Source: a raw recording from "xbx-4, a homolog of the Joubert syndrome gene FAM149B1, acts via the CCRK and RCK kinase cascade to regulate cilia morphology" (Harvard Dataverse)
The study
The authors film GFP-tagged XBX-4 in sensory cilia of live worms, wild type or mutant for dyf-18 (DYF-18 is the worm CCRK kinase), in AWA, amphid and phasmid neurons. The collection was made for kymographs and particle velocities; all deposited recordings are included, also those filed as not moving or discarded, so particle movement should not be assumed.

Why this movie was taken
It is one of several wild-type AWA recordings, comparable with dyf-18 ones. It shows a live head, at the cilia of the AWA olfactory neuron. Grey is XBX-4::GFP, expressed from a gpa-4-derived AWA promoter (promoter and tag order inferred from the file name); dendrites and autofluorescence may also appear. Single plane, one channel (488 nm), 512 x 512 px, 0.133 µm per pixel; 204 frames, 0.301 s apart, 0 to 61.1 s. No stimulus is recorded; age, immobilisation and orientation are unknown. Smoothed (0.8 px), fixed contrast, gamma 0.59, no bleach correction; bright spots may clip and brightness cannot be compared between movies. The stack was probably motion-aligned, so shifting black edges and whole-image jumps or rotations can be artefacts.

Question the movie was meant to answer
Where is XBX-4::GFP in wild-type AWA cilia, and does any of it move along them during the recording?

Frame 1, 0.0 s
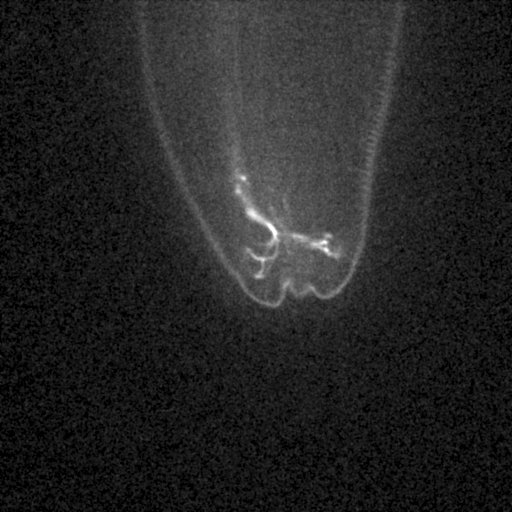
The AWA olfactory neuron is carrying XBX-4 in its branched cilium at the tip of the nose. AWA sends a dendrite forward to the lips and ends in a tree-like cilium, which in other work houses odorant receptors such as ODR-10, the diacetyl receptor; branching probably gives those receptors more membrane. Cilia make no protein, so kinesin-II and OSM-3 carry cargo outward along microtubules and IFT-dynein returns it. DYF-18/CCRK is among the kinases that tune this transport and cilium length (PMC9391949), so this wild-type recording provides the reference for where XBX-4 sits and whether it travels.

XBX-4::GFP is clearly enriched in the cilium over the dendrite, which shows only as a faint streak from behind. Two spots lie near the dendrite's end, and a strongly labelled trunk runs roughly 9 µm from them to a bend. The spots may mark the ciliary base, but electron microscopy found branching only about 1.2 µm beyond the AWA transition zone (PMC3965213), so the true base could lie further along this trunk. Thinner branches spread from the bend: one set forks near the lips, while another crosses the head to a knobbed, forked end. One AWA cilium normally sends branches to both the dorsal and ventral lips (PMC3965213), so both sets could be its own; the partner AWA is the alternative. The cuticle outline is probably autofluorescence. XBX-4 therefore reaches distal branches, but one frame cannot separate moving particles from resident protein.

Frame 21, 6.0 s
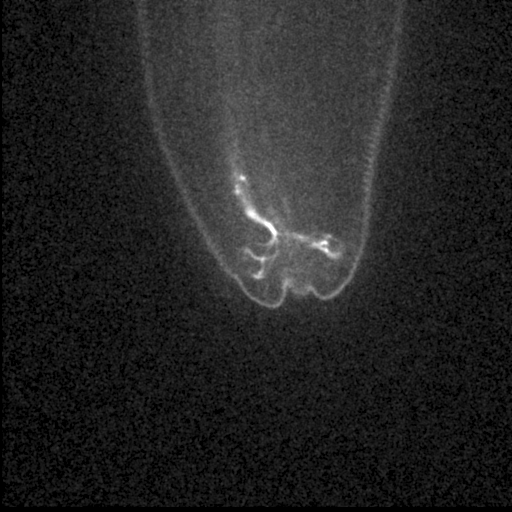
The AWA cilium keeps its XBX-4 distribution essentially unchanged over these six seconds. The two spots near the presumed ciliary base stay put, the trunk remains strongly labelled to its bend, and the lip-ward fork keeps its shape, so most of the visible XBX-4 behaves as a persistent pool, perhaps held by the axoneme or membrane.

That does not exclude transport. In other worm cilia, IFT trains move at roughly 0.5 to 1.3 µm/s, so one could cover about 3 to 8 µm in this time, and balanced outward and return traffic would leave the overall pattern steady. Against so bright a trunk, weak particles would also be hard to see, and no discrete spot can be followed along it here.

The arbor across the head ends in a somewhat more continuous, hooked outer branch. XBX-4 may have shifted locally there, but slight tilt or focus drift of the fine branches is at least as likely.

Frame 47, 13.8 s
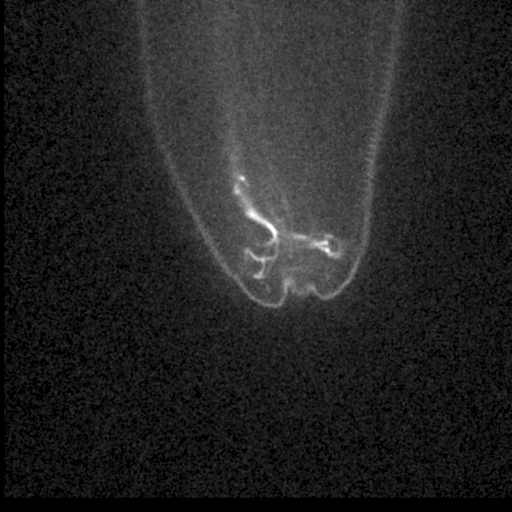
The AWA cilium is still holding XBX-4 in the same places, now for nearly 14 s: in both presumed basal spots, along the trunk to its bend, and in the distal branches. At typical worm IFT speeds a train could have travelled about 4 to 10 µm in these 8 s, roughly the trunk's length, yet no XBX-4 spot can be followed outward or back. The stable pattern therefore strengthens the case for a large resident or steadily replenished pool, while faint trains within it remain possible.

Both spots stay separate from each other and from the trunk, about 2 µm apart, and a fainter edge curves forward from the rear one. XBX-4 may therefore outline a wider stretch of process here, though two overlapping strands would look alike. The far arbor's end curls into the same open loop as at 6 s, with no sign of new branch growth.

A faint strand runs backward from near that arbor's root. It could be an out-of-focus process of the partner AWA, a fine branch of this cilium, or autofluorescent tissue; this plane cannot settle it.

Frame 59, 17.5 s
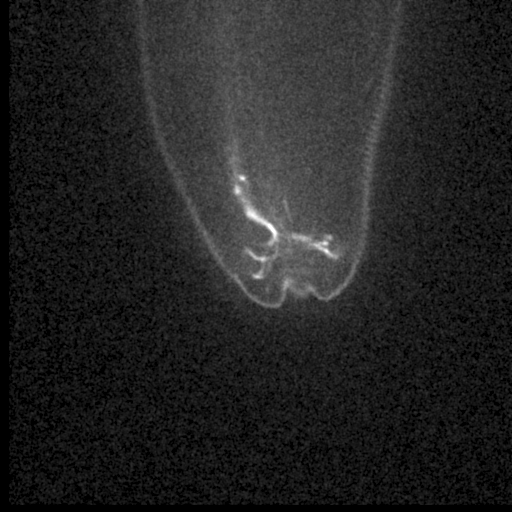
The AWA cilium again keeps its XBX-4 pool in place, with the trunk labelled to its bend and the lip-ward fork keeping its shape. Both presumed basal spots stay distinct at their old positions and the forward one brightens by nearly a fifth, without any spot leaving it. A typical IFT train could have covered about 2 to 5 µm here, but no spot can be followed along the trunk.

The far arbor's loop fades and it now ends in a straighter fork with a small knob. This comes with a slight shift of the head, so the branches have probably tilted through the focal plane; neither branch remodelling nor cargo movement is needed to explain it.

The faint strand behind that arbor now shows as a thin segment of about 3 µm, a little crisper than before. That fits a slender process coming into better focus, but its connection to the arbor remains unresolved.

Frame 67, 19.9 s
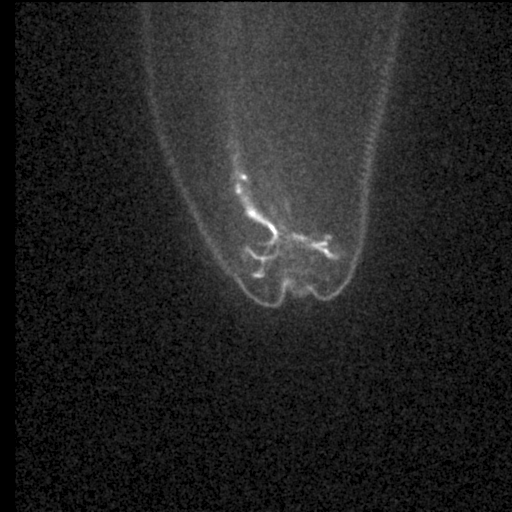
The AWA cilium holds its XBX-4 pool in place over these 2.4 s. A train at typical worm IFT speed would cover only about 1 to 3 µm in this time, and no XBX-4 spot can be followed making such a step along the trunk or into the branches. The two presumed basal spots are therefore better read as local accumulations, perhaps protein docked near the base, than as cargo leaving on trains, though faint trains within the trunk remain possible.

The spots and the trunk's brighter middle stretch all strengthen together, by up to about a tenth, while the finest connections beyond the bend weaken and the bend itself hardly changes. Such a rear-to-front contrast, appearing everywhere at once, fits the cilium tilting so that its rear part sits better in focus. Import of XBX-4 at the base would be expected to arrive as a front moving forward, which is not seen. The thin segment behind the far arbor keeps its strength, and that arbor keeps its forked shape.

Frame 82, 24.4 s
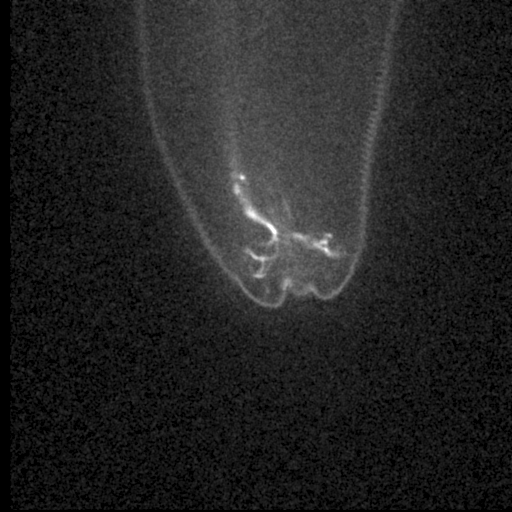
The AWA cilium still holds most of its XBX-4 in fixed places. Over these 4.5 s a typical worm IFT train could cover about 2 to 6 µm, yet both presumed basal spots and the brighter stretch midway along the trunk remain. That stretch is therefore not one slowly advancing cargo. It more likely marks a local accumulation, or a place where the cilium is thicker or better in focus.

The spots and that stretch dim together by about 15%, undoing their earlier rise, while the bend keeps its brightness. The rear part also swings about 0.2 µm sideways relative to the bend, so tilt out of focus explains the loss better than XBX-4 leaving. From about 21 s a slight dip in labelling also appears near the bend and drifts toward the base at roughly 0.7 µm/s, reaching about halfway to the patch and beyond by now. A gap between returning cargoes would look like this, but so would a tilting trunk, so I do not count it as transport.

The strand behind the far arbor stays visible near its root, with no continuous connection, and the far arbor ends in an open fork.

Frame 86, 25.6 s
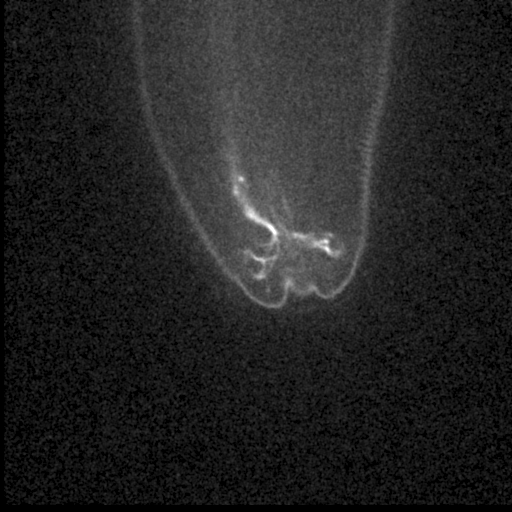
The AWA cilium keeps its XBX-4 pool in place over these 1.2 s, when a typical worm IFT train would advance only about 0.6 to 1.6 µm. The trunk's brighter middle stretch and bend hold their positions, and no XBX-4 spot advances stepwise from them into the branches.

Both presumed basal spots shift together by about 0.2 µm relative to the bend, keeping their spacing and nearly their brightness. Two cargoes would be unlikely to move in step sideways across the cilium, so the base has swung with the head rather than released XBX-4.

At the same moment the far arbor's knob and the outer arm of the lip-ward fork dim, while a faint loop just begins to show at the arbor's end. Changes in several branches within a second fit tilt through the focal plane better than remodelling or cargo delivery.

Behind that arbor, a second faint strand brightens beside the first. They could be processes of the partner AWA or fine branches of this cilium, but autofluorescent tissue around the mouth is also possible, so the arbor's parent cilium remains unresolved.

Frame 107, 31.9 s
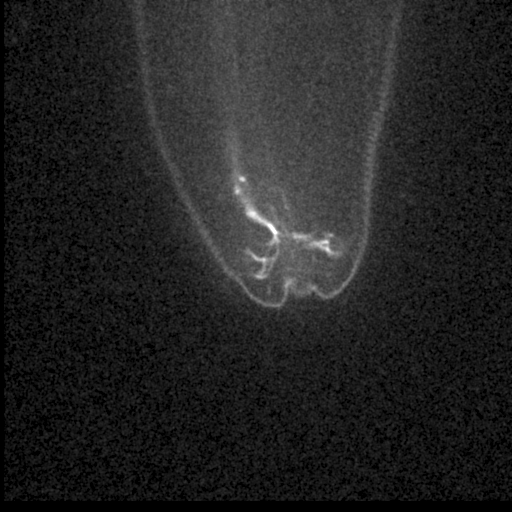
The AWA cilium still keeps its XBX-4 in the same compartments. Over these 6.3 s a typical worm IFT train could travel about 3 to 8 µm, but the trunk's brighter middle stretch and bend hold their positions, and no XBX-4 spot can be followed between them. Both presumed basal spots keep their spacing, still displaced sideways with the swung base. Their persistence favours anchored accumulations, although exchange of individual molecules would be invisible here.

The slight dip in labelling that was drifting baseward reaches past the trunk's middle stretch by about 28 s and is then lost. It covered about 5 µm at roughly 0.7 µm/s, which lies within the range of worm IFT but below the roughly 1.1 to 1.3 µm/s usual for return traffic (PMC3112216). Because it passed while the base was swinging and dimming, tilt remains at least as likely as a gap in transport.

The far arbor dims slightly and the second strand behind it fades, leaving the first as strong as before. The strands stay separate, and nothing yet ties either to the arbor.

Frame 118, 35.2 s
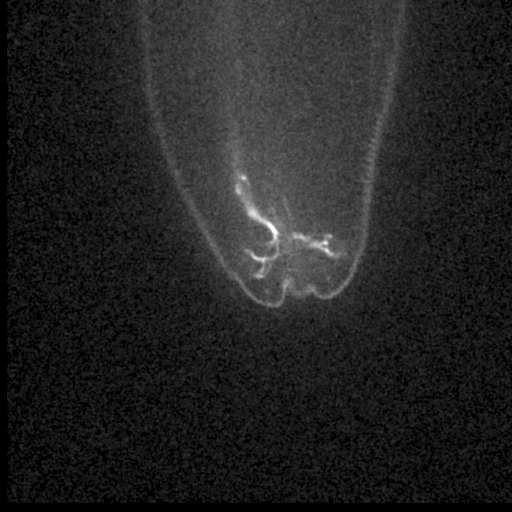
The AWA cilium keeps its XBX-4 pool along the same trunk and branches over these 3.3 s, in which a typical worm IFT train could cover about 2 to 4 µm. No XBX-4 spot can be followed along the trunk, whose brighter middle stretch stays in place but dims slightly and looks smoother.

The two presumed basal spots swing back together by about 0.2 µm, close to where they began, again as one unit. The faint edge curving forward from the rear spot is still there, so XBX-4 may line a wider stretch of process or two closely spaced strands. This supports a fixed structure near the base rather than cargo in transit.

The outer arm of the lip-ward fork brightens and the trunk's bend curves more continuously into that fork, supporting their being one cilium. The link from the bend to the far arbor remains faint, and that arbor's loop weakens again toward a knobbed fork, as tilt would produce. The two strands behind it remain separate.

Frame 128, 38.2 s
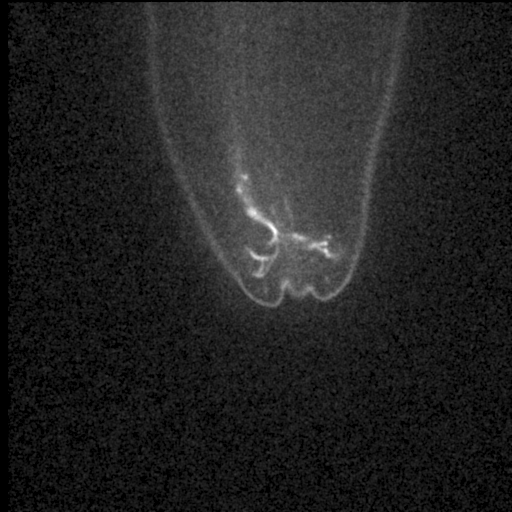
The AWA cilium again holds its XBX-4 pool along the same trunk and branches. Over these 3 s a typical worm IFT train could cover about 2 to 4 µm, yet the compact bright patch midway along the trunk sharpens slightly without advancing, and no XBX-4 spot can be followed from it toward the bend or back to the base. It therefore still looks like a local accumulation or a thicker stretch of cilium, within which faint trains could pass unseen.

Both presumed basal spots move together by another 0.2 µm in the direction of the last swing, keeping their spacing. The base behaves as one attached structure that moves with the head.

A faint bridge between the trunk's bend and the far arbor is slightly clearer, though barely beyond its usual flicker. It could be a branch of the same cilium, but partner AWA processes overlapping there could look alike. The arbor's forked end dims and narrows as the head turns slightly, which fits tilt better than XBX-4 leaving.

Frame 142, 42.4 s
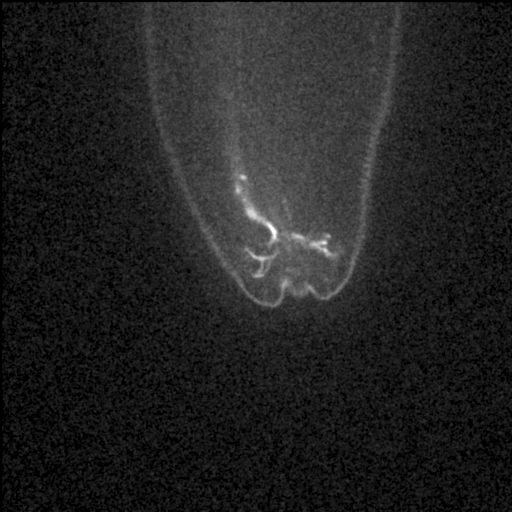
The AWA cilium shows no clear redistribution of XBX-4 over these 4.2 s, time for a typical worm IFT train to cover about 2 to 5 µm. Both presumed basal spots and the trunk's middle patch keep their brightness and their places to within about 0.15 µm, and no XBX-4 spot can be followed between them or into the branches. The patch has now outlasted many possible train transits, so it is better explained by retained or continually exchanged protein than by one moving cargo.

The thin connections beyond the bend change no more than they flicker from moment to moment: the curve to the lip-ward fork keeps its strength, and the bridge toward the far arbor stays faint. The outer arm of the lip-ward fork and the short curved branch near the bend dim a little, which slight defocus could explain. The bridge remains weak evidence that the far arbor belongs to this cilium, and the faint strands behind that arbor, little changed, do not settle its origin.

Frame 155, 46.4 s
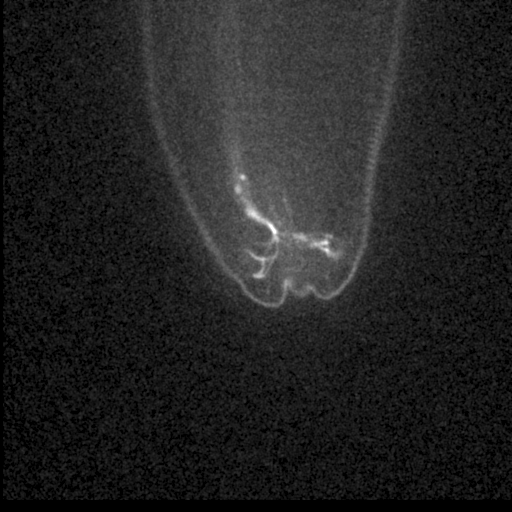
The AWA cilium keeps XBX-4 in its established pools. A typical worm IFT train could cover about 2 to 5 µm in these 4 s, but both presumed basal spots and the trunk's middle patch stay in place, and no XBX-4 spot can be followed along the trunk or into a branch.

The two branch sets change in opposite directions. The curve toward the lip-ward fork and that fork's outer arm dim by about a fifth, while the far arbor's outer end brightens and its loop shows faintly again. XBX-4 passing from one set to the other would have to cross the bend, where no moving signal is seen, so the cilium has more probably tilted to bring the far arbor into better focus. The brightening also shows that bleaching alone did not cause its earlier dimming.

The bridge between the bend and the far arbor stays faint, and the two strands behind it are little changed. The arbor's parent cilium remains unresolved.

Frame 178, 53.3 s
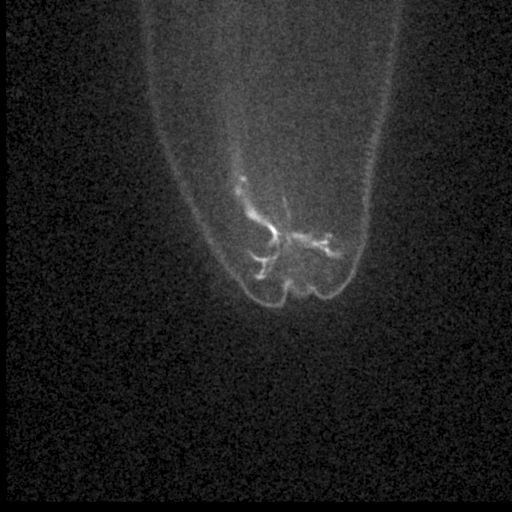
The AWA cilium dims toward its rear while XBX-4 stays in the same pools over these 6.9 s, enough for a typical worm IFT train to cover about 3 to 9 µm. From about 50 s both presumed basal spots and the trunk's middle patch lose some 10 to 20% of their signal, yet the bend hardly changes. No XBX-4 spot can be followed between them or into the lip-ward fork, and neither branch set gains what the rear loses. Tilt of the rear trunk out of focus explains this better than outward transport; bleaching alone should have dimmed the bend as well. Some loss of XBX-4 into the dendrite cannot be excluded.

The far arbor also dims at its outer end and its loop is lost, while the lip-ward fork's outer arm weakens slightly.

Of the two strands behind the arbor, one is now a crisp process of about 3 µm pointing at the arbor's root, while the other is nearly lost. This keeps open a separate route into the arbor, perhaps from the partner AWA, but a gap remains and a faint link to the trunk's bend persists.

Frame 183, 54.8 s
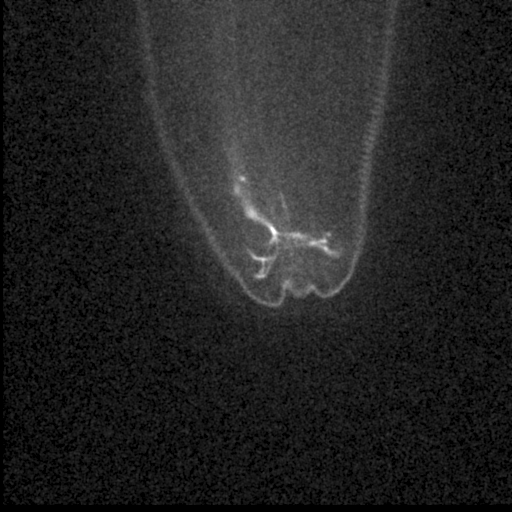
The AWA cilium keeps its XBX-4 in the same pools over these 1.5 s, while the link between the trunk's bend and the far arbor comes into view almost without a gap. XBX-4 labels this fine process over about 2 µm. Its signal rises by about half within roughly a second, starting near 53 s, and then stays up. A typical worm IFT train would need roughly 1.5 to 4 s to cross that distance, and no XBX-4 spot can be followed across it, so an existing branch moving into focus is more likely than new cargo or growth.

This is the strongest view so far of the far arbor as a branch of the same cilium. One AWA cilium normally spreads branches into both the dorsal and ventral lips (PMC3965213), which such a split at the bend would match, although overlapping partner AWA processes remain possible. The thin strand behind it still points toward the arbor's root. Both presumed basal spots and the trunk's middle patch stay put but keep dimming, as expected if the tilt that reveals the link carries the rear trunk out of focus.

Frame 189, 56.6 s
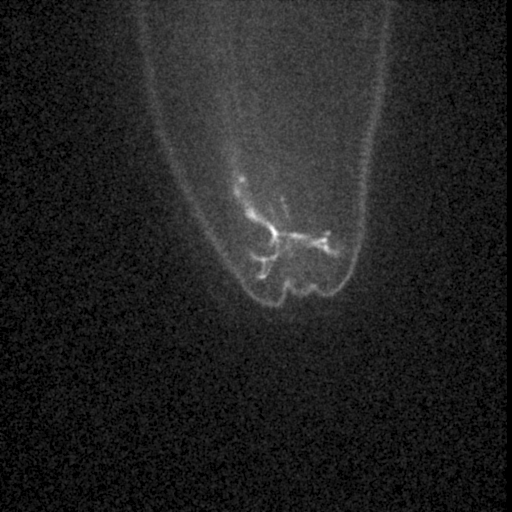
The AWA cilium keeps its XBX-4 pools in place over these 1.8 s, and its far arbor still looks joined to the trunk's bend. A typical worm IFT train would advance about 1 to 2 µm in this time, but the faint presumed basal spots and the trunk's middle patch only shift slightly with the head, and no XBX-4 spot can be followed along the trunk or across the link.

The bend now runs into both branch sets at once: a fine curve brightens toward the lip-ward fork while the link to the far arbor persists. This adds support for one cilium dividing at the bend, with overlap from the partner AWA still possible.

The ends of both sets weaken together, at the far arbor's outermost tip and the lip-ward fork's outer arm. The links are gaining as the tips fade, so tilt through focus explains this better than XBX-4 leaving the tips or branch remodelling. The thin strand behind the far arbor stays as clear as before, still without a visible junction.

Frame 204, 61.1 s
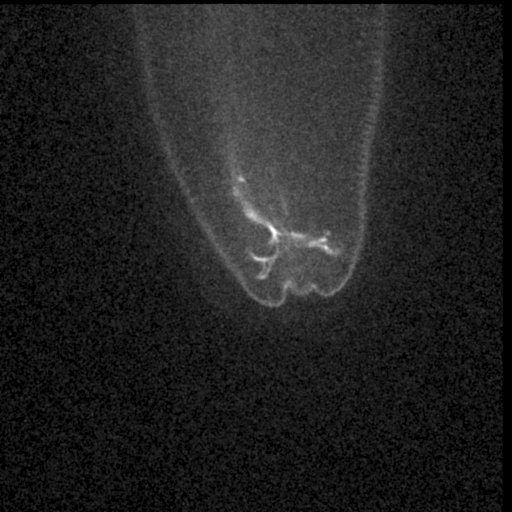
The AWA cilium ends the minute with XBX-4 in the same pools it started with, but its rear part has dimmed. Both presumed basal spots and the trunk's middle patch keep their sites, yet hold about 35 to 45% less signal than at the start, against about 10% less at the bend. Bleaching could account for the smaller loss; the larger one more probably reflects the rear trunk tilting out of focus than XBX-4 leaving it, since the patch also looks softer and wider. A typical worm IFT train could have covered about 2 to 6 µm in these 4.5 s, but no XBX-4 spot can be followed along the trunk.

The link to the far arbor persists without a clear gap, the lip-ward fork's outer arm partly recovers, and the far arbor's stem and the strand behind it dim. The arbor most likely branches from this cilium at the bend, but overlap with the partner AWA is not ruled out.

Wild-type AWA thus keeps XBX-4 from the presumed ciliary base into the distal branches, with no directed particle resolved. Followed frame by frame, the trunk shows no steady stream in either direction, and a train adding even about 5% of the trunk's signal along its whole length should have stood out. Weaker or shorter-lived traffic, diffusion and exchange remain possible.

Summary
The AWA neuron sends a dendrite to the nose and ends it in a branched cilium, which in other work carries odorant receptors. Cilia make no protein, so XBX-4 must be imported; motors carry cargo along ciliary microtubules, while some proteins enter by diffusion. Here XBX-4::GFP is much stronger in the cilium than in the faint dendrite. It fills a trunk about 9 µm long, from two spots near the presumed base to a bend, then a lip-ward fork and a far arbor.

This layout lasted from 0 to 61.1 s. The two spots stayed distinct and moved only together, by 0.2–0.3 µm, as the base swung with the head. They and the trunk's middle patch dimmed by about 35–45% overall, most clearly after 50 s, while the bend lost only about 10%. The link from the bend to the far arbor was faint until about 53 s, then brightened within roughly a second and stayed. Tilt through focus, with mild bleaching, probably explains these changes. No clear growth or loss of branches was seen.

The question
The movie answers the question partly. Localisation is fairly clear: wild-type AWA holds XBX-4 from the presumed ciliary base through the trunk into distal branches. The base lacks an independent marker, and the far arbor could include the partner AWA.

Movement was not resolved here. Followed through all 204 frames, the trunk shows no steady outward or return stream; a train adding about 5% of its signal along the whole trunk should have been visible. One slight dip drifted baseward at roughly 0.7 µm/s between about 21 and 28 s, but it coincided with tilt and is not secure. Saturation at the bend, weak thin branches and focus changes limit the test. Another wild-type recording from the same collection (AWA-wt_050) does show repeated outward movement at about 0.8 µm/s beyond its trunk, so this movie should not be read as showing that XBX-4 is immobile in AWA. In AWA, the IFT protein OSM-6 has been seen moving in the main stalk but only very rarely in thin branches (PMC11593760).

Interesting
1. XBX-4 keeps a brighter patch midway along the trunk throughout, dimmer and softer by 61.1 s. It could be a binding site, or simply a thicker or better-focused stretch. I am confident that it persists, but not of its cause. Photobleaching the patch, with co-imaged membrane and axoneme markers, would separate retention from exchange and thickness.

2. XBX-4 forms two spots about 2 µm apart near the dendrite's end, with a fainter edge beside them. They could mark the periciliary membrane and the transition zone, or two overlapping structures. Electron microscopy places branching only about 1.2 µm beyond the AWA transition zone (PMC3965213), so the base could lie further along the trunk. My confidence in any identity is low. Co-labelling with a transition-zone marker such as MKS-5 and an IFT protein, in z-stacks, would test it.

3. XBX-4 labels an arbor reaching across the head, joined to the bend by a link seen best after 53 s. One AWA cilium normally sends branches to both dorsal and ventral lips (PMC3965213), so I moderately favour one cilium over two meeting there. Mosaic labelling of a single AWA, or volume imaging, would decide.

